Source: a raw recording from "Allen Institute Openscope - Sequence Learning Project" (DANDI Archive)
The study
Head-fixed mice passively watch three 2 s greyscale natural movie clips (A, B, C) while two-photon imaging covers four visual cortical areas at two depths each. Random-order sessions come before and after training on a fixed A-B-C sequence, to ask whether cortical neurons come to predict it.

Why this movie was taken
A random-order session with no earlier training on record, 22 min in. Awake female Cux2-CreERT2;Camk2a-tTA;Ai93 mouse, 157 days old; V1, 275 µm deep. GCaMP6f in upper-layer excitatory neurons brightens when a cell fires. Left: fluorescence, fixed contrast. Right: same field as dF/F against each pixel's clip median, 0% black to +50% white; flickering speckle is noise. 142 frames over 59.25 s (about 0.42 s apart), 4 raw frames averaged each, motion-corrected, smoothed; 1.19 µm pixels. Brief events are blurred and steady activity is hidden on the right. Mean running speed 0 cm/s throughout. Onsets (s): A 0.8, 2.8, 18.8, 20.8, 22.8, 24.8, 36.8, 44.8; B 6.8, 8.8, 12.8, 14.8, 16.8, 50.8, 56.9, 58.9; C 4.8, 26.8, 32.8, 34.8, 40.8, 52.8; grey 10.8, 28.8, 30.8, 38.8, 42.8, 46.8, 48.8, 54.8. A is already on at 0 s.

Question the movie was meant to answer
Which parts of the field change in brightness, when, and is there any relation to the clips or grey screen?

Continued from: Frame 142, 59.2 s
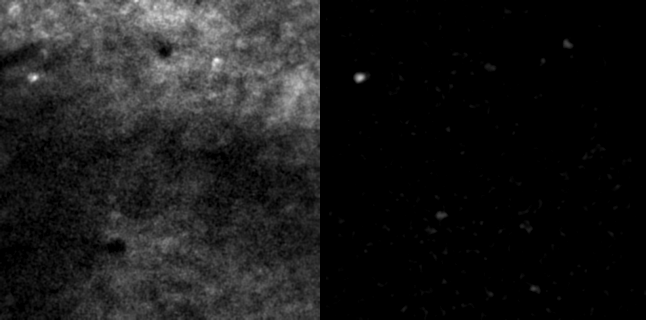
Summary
Excitatory V1 neurons sum visual and internal input. When they spike, calcium enters and GCaMP6f brightens, then dims as calcium is cleared. Here firing was sparse and shifting: small, scattered groups were active for about a second, then gave way to others or to near-silence. Scattered bursts came during A (2.1 and 38.2 s), B (16.0, 17.6–18.1, 51.7 and 58.0 s), and grey (12.6, 30.7–32.8, 43.7–45.0, 48.3–50.4 and 56.7 s). C more often showed one or a few strong cells, as at 34.9, 41.6 and 42.4 s. Lulls occurred at 15.1, 39.9, 47.5 and 55.5 s. Most cells faded within one or two frames, but a few stayed bright for two seconds or more, probably by repeated spiking: the edge neuron beside the elongated vessel at 30.3–32.8 s and the one below that vessel from 56.7 s. Local inhibition probably helps keep the active set small, but the movie does not show it.

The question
Yes for B at the population level, and partly for single cells. Soma-sized spots across both halves brighten, and a fainter field-wide signal rises and falls. In all seven complete B showings that signal was low early (on average 1.8% below its median at 0.3 s), high in mid-clip (4.0% above at 1.1 s) and falling again before the end. A, C and grey had no such consistent rise (clip labels shuffled, p about 0.0001, with the windows chosen after viewing). In other V1 work, neuropil responses were likewise more reliable than those of neighbouring somata (PMC5519560). The spatial pattern of active somata was also more alike between repeats of the same clip than between different clips (shuffle p below 0.001), so some cells follow the movies.

Individual candidates fire in only some repeats: a neuron near the upper border about 1.4 s into most A showings, a lower-field neuron strong in three B showings and clearly active only in B, and a lower neuron late in three C showings. Any one could still be chance among nearly 300 sites. Grey evoked no fixed response: firing was strong at 30.7 and 44.1 s but nearly absent at 39.9 and 55.5 s. A PM recording from the same mouse showed a smaller mid-B rise, but V1 eleven days later showed no clear one, so generality is untested. Prediction cannot be judged.

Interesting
1. Cells in a stationary mouse fire in staggered, seconds-long bouts during grey (30.3–32.8, 43.7–45.0 and 47.9–50.4 s). This could reflect internal replay-like activity or arousal changes. I am fairly confident of the bouts, not of the cause. Pupil and face video, plus a long grey recording, could test whether arousal predicts them or cell order repeats.

2. The field-wide signal can separate from somatic firing: it was lowest during strong grey firing at 43.7–44.1 s and high at 37.0 s without bright somata. Neuropil may carry input that local cells do not follow. Confidence is moderate: lateral shifts were negligible and vessel contrast gave no clear sign of a focus change, but depth was not tracked directly. A calcium-independent marker and separate imaging of axons would help.

3. Close neighbours, about 12–35 µm apart, sometimes fire together: a pair at 43.3 s, a trio at 45.8 s and a pair at 54.2 s. They may share input, but signal spread or chance could explain this. Confidence is low to moderate. Cell segmentation, neuropil subtraction and distance-dependent correlations against shuffled data would test it.

